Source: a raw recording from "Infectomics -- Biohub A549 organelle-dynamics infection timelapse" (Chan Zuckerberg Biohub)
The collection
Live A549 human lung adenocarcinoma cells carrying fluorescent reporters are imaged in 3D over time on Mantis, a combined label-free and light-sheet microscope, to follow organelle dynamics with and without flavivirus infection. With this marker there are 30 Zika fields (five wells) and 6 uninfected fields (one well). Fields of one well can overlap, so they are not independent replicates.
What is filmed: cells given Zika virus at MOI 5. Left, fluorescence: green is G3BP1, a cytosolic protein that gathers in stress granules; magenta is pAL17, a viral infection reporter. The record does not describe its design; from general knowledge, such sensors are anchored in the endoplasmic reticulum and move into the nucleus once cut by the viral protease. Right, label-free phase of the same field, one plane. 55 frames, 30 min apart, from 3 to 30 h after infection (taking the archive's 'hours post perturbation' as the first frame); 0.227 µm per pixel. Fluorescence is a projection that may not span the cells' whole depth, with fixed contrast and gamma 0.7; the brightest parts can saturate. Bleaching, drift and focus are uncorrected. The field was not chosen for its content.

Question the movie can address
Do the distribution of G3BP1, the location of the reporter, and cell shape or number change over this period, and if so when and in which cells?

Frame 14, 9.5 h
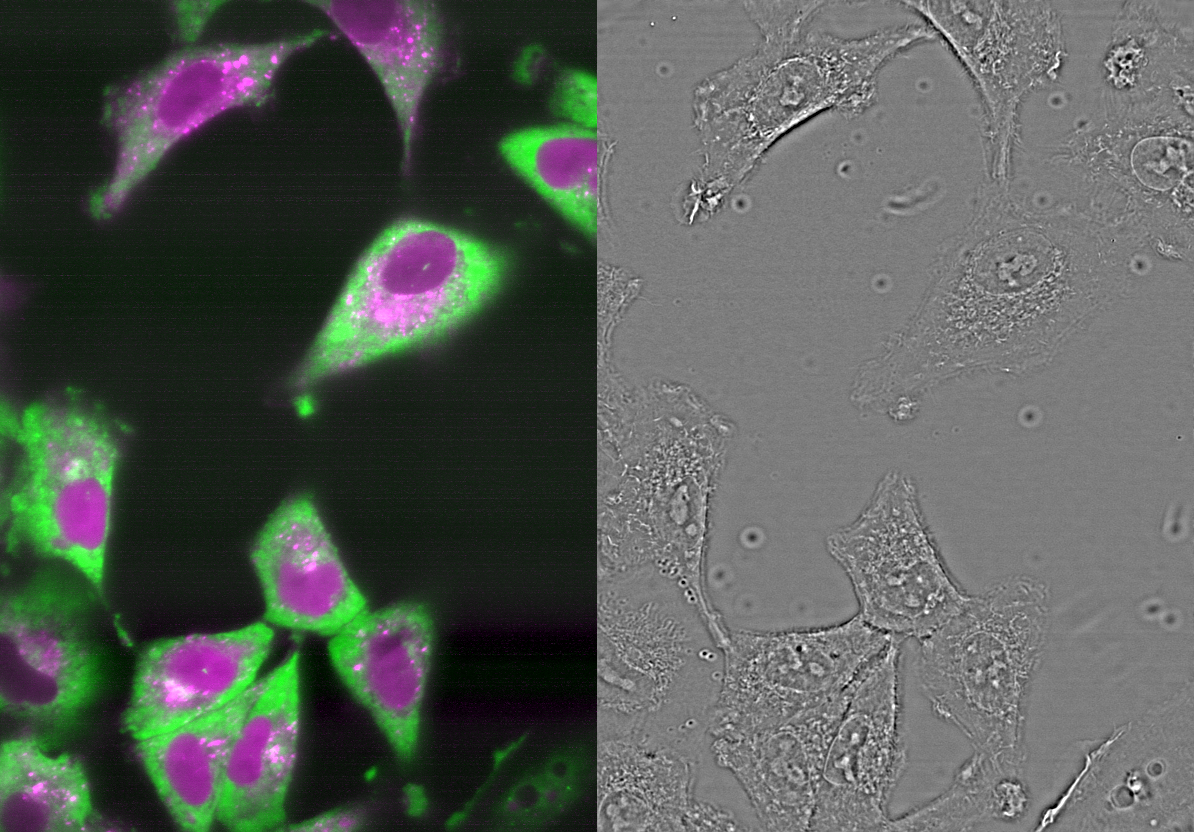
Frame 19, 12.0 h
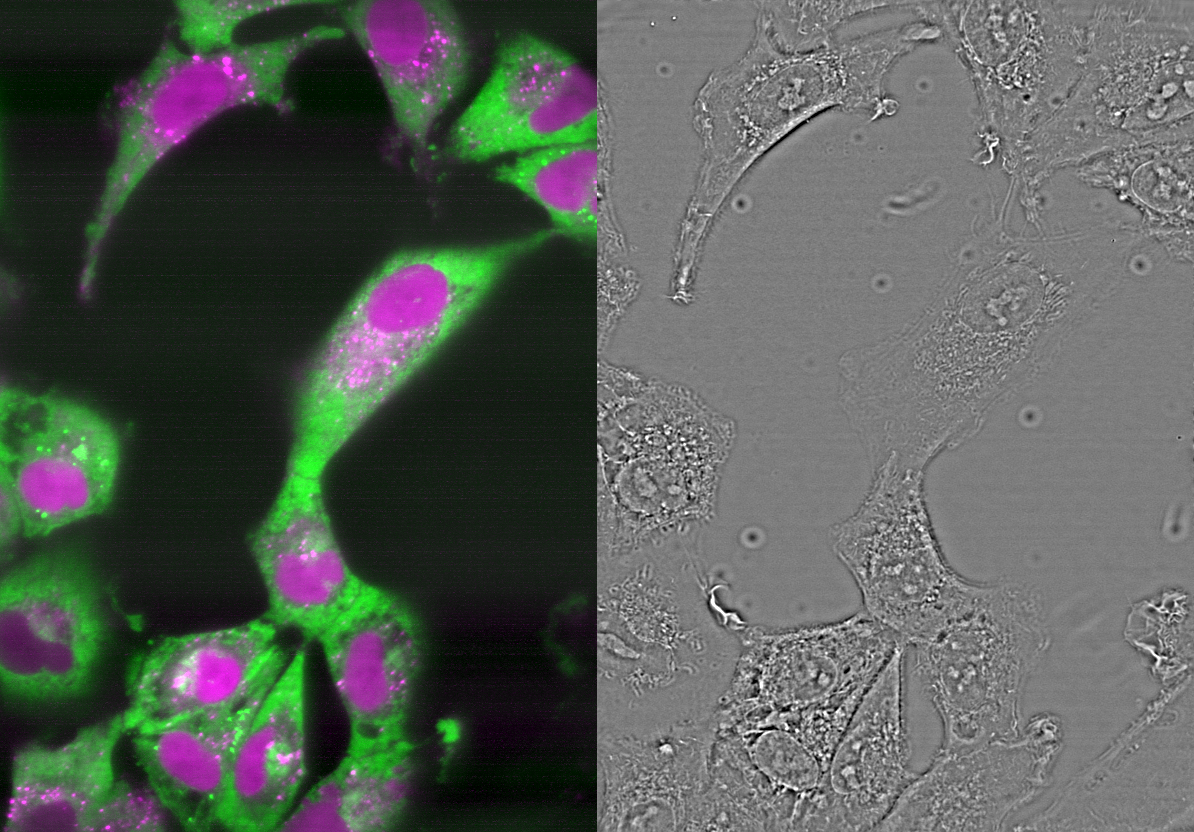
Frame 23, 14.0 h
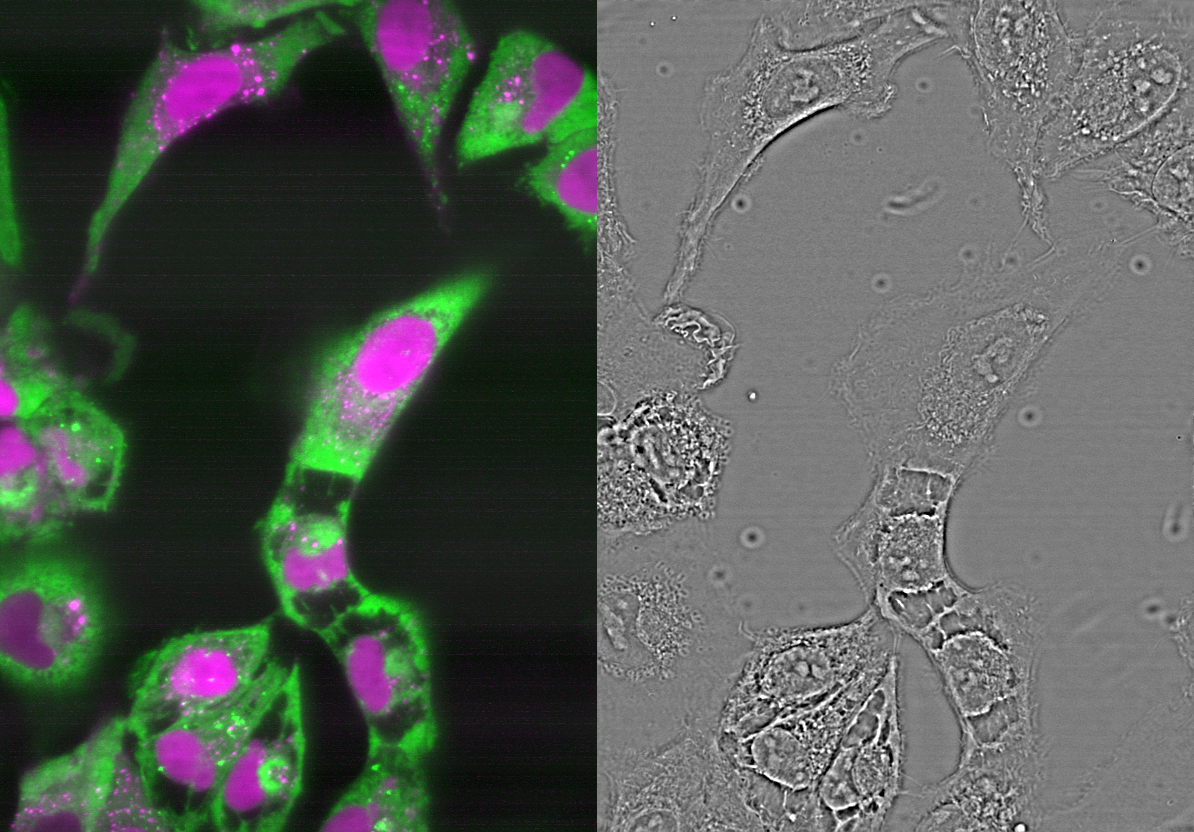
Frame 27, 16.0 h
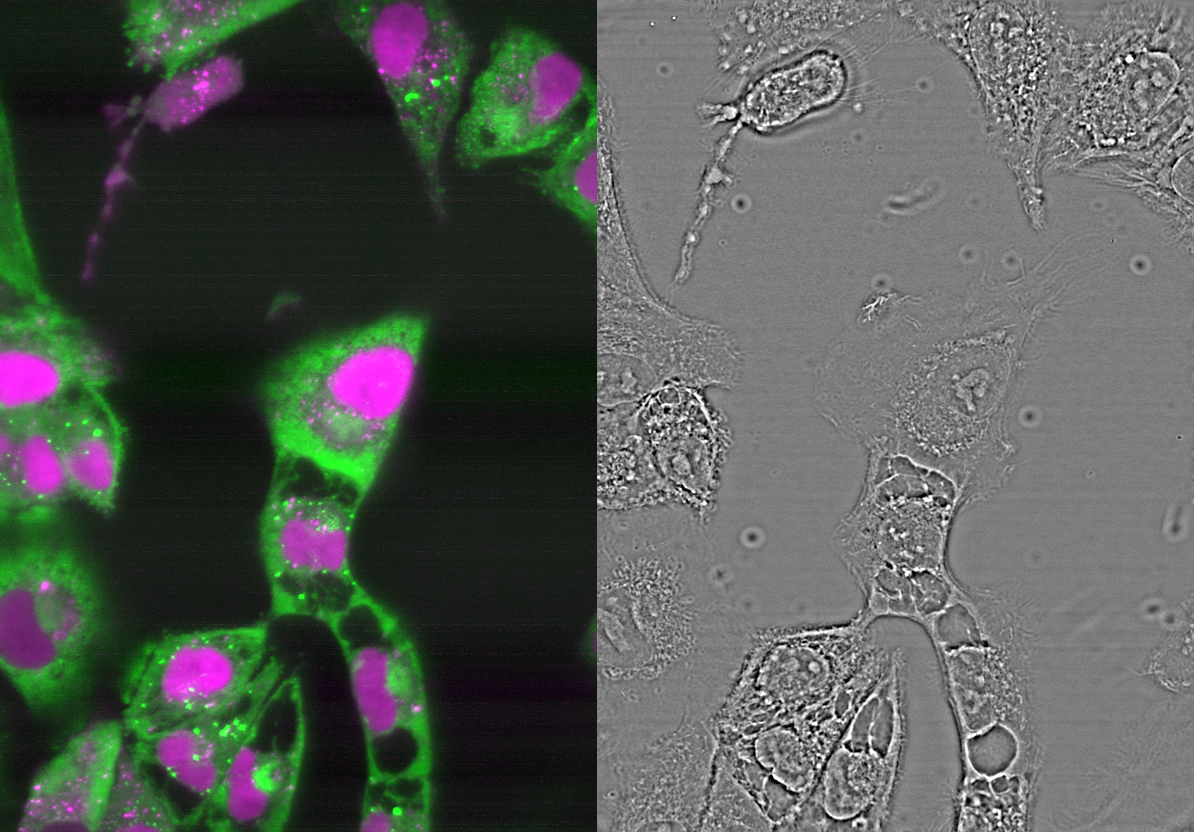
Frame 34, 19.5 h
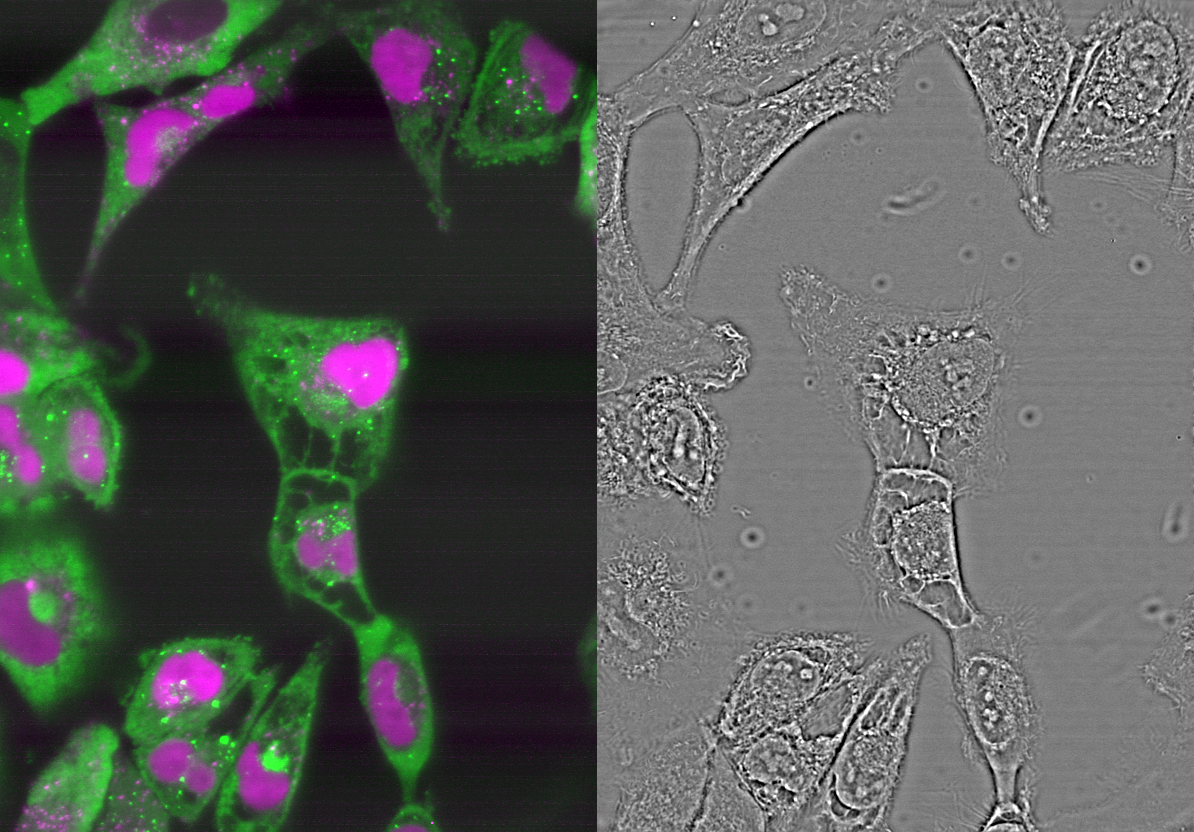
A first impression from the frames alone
A juxtanuclear G3BP1 pool recurs in several cells and is spared by the vacuoles around it. Seen: a one-sided G3BP1-rich cap or pool lies against the nucleus in the left-edge sister (from about 9.5-10.5 h), the right-hand cell of the pair (12-12.5 h), the upper daughter (13-15 h), the central cell (16-20.5 h, compacting just before collapse) and more weakly the lower daughter (16-19 h). In the upper daughter the pool stays filled while G3BP1-free compartments open on both sides. Inference: this is a shared early state of which the large left cell's mass is the extreme, and it is a structured zone that swelling membranes do not enter. It appears before or separately from the scattered foci.

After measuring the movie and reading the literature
A stress-granule protein pools beside nuclei of Zika-infected cells
In six followed cells of a Zika-infected field, the stress-granule protein G3BP1 gathers into a patch beside the nucleus, before granules in four of them; in one cell the patch visibly broke into fine grains as granules formed elsewhere, and a second cell showed a milder version.

First, what could not be tested: the movie has no viral, ER or centrosome marker and no 3D volume, and my automated counts failed to give a pool frequency in infected versus uninfected cells. The identity of the pool is therefore inference.

The observation itself holds. In 6 of 6 cells followed, picked because they had pools, G3BP1 forms a patch against the nucleus, peaking at about 2.3 to 4.7 times the adjacent cytoplasm. In the right-hand cell of the pair it becomes a ring or C in a dented nucleus. Some stated times need correcting: that cell has its pool by 10 h and the lower daughter by 13 h. In 4 of 6 cells the pool was seen before foci, by about an hour in the left-edge sister and by many hours in the right-hand cell. Vacuole sparing is clear in one cell, the upper daughter, where phase shows nucleus and pool in one granular block between vacuoles.

Against it: early pools stand out from a dim halo, not always from the rest of the cell; in the central cell at 15.5 h pool and far cytoplasm are 0.57 and 0.62. A projection effect could contribute to that early contrast. It explains less well the late pools, about twice as bright as far cytoplasm, or the sudden change to grains. Saturation makes peak values lower limits and flattens texture.

That change was not in the first reading. Between 15.0 and 15.5 h the upper daughter's smooth pool became fine grains in place as foci appeared around the cell. The central cell did so more mildly at 18.5 h and regained a smooth pool before collapse. That is one clear and one milder case of six; it was not looked for in other movies.

By eye, pools appear in 3 of 3 other Zika movies opened and not in 2 uninfected fields of one well, apart from small specks. This was not blinded, and the controls are denser.

Best explanation, inferred: G3BP1 in or around the viral replication compartment. Shape and position match the ZIKV viroplasm and one-sided clusters in A549, and G3BP1 colocalises with viral double-stranded RNA in Huh7. But a study in A549 found no G3BP1 enrichment there. An aggresome, compacted granules or projection remain possible. That the pool is an early stage of the large left cell's mass is not shown.

The nearest paper read, PMC6613768, reports recruitment in fixed cells. What is left as new is the live order of events, resting on few cells.

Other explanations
1. Aggresome or centrosomal protein collection, possibly of the reporter protein itself (about 20%; overlaps with the above). For: compact, juxtanuclear. Against as sole cause: smooth-to-grain change in one cell and return to smooth in another.
2. Projection: thicker cytoplasm or rounding, with organelles dimming a halo around it (about 15%). For: no 3D data; early pools equal far cytoplasm; central cell brightest just before collapse. Against: late pools exceed far cytoplasm about twofold in spread cells; ring with dim core; abrupt change to puncta; not evident in crowded controls.
3. Compacted stress granules (about 10%). For: the left sister's pool is knobbly at frames 15-20. Against: smooth for hours before foci in three other cells.
4. Ordinary Golgi/centrosome zone (about 5%). Against: controls usually level or dimmer there; for: a few control specks.
The first reader's 'shared early state leading to the large left mass' is not shown: that cell rises steadily (frames 27-36), but other pools dissolve, turn granular or end in death.

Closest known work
Nearest: PMC6613768 (passages read): fixed ZIKV-infected Huh7, MOI 5, one day; G3BP1 colocalises with dsRNA and E protein and co-purifies with replication complexes. Same recruitment idea; no live timing, vacuoles or pool-to-grain change in the passages read. Left as new: the live order of events, in few cells.
PMC10830107 (passages read): A549; SGs in 10% of ZIKV-infected cells at 24 h; G3BP1 NOT enriched in replication organelles; conflicts with the identity proposed.
PMC8699624 (passages read): toroidal viroplasm, concave nucleus; no G3BP1 in the passages read.
PMC13288479 (passages read): one-sided, aggresome-like vesicle clusters in A549; G3BP1 as SG marker in WNV.
PMC10754076 (passages read): live ER convergence into perinuclear compartments of 50-300 µm²; search for G3BP gave no passage on it.
PMC12282152 (abstract only): an arterivirus recruits G3BP1 to replication sites without SGs.
Figures were not available.

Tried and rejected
Three automatic measures failed. Two spot detectors flagged ordinary cytoplasmic wedges in controls too. The per-nucleus ratio, fraction above 1.5, Zika four fields versus controls two fields: 3-12 h 18-41% vs 17-25%; 12-21 h 34-44% vs 14-19%; 21-30 h 15-34% vs 21-31%. Only the middle interval separates; medians overlap throughout (12-21 h 1.23-1.44 vs 1.24-1.32). Its positive check missed the upper daughter's pool at frames 23 and 25, so it supports neither side. So the would-refute test, frequency in uninfected cells, is not settled by measurement. A check returned no output. Not done: alignment to nuclear reporter rise, automated foci timing. Vacuolation searches did not return primary ZIKV papers.

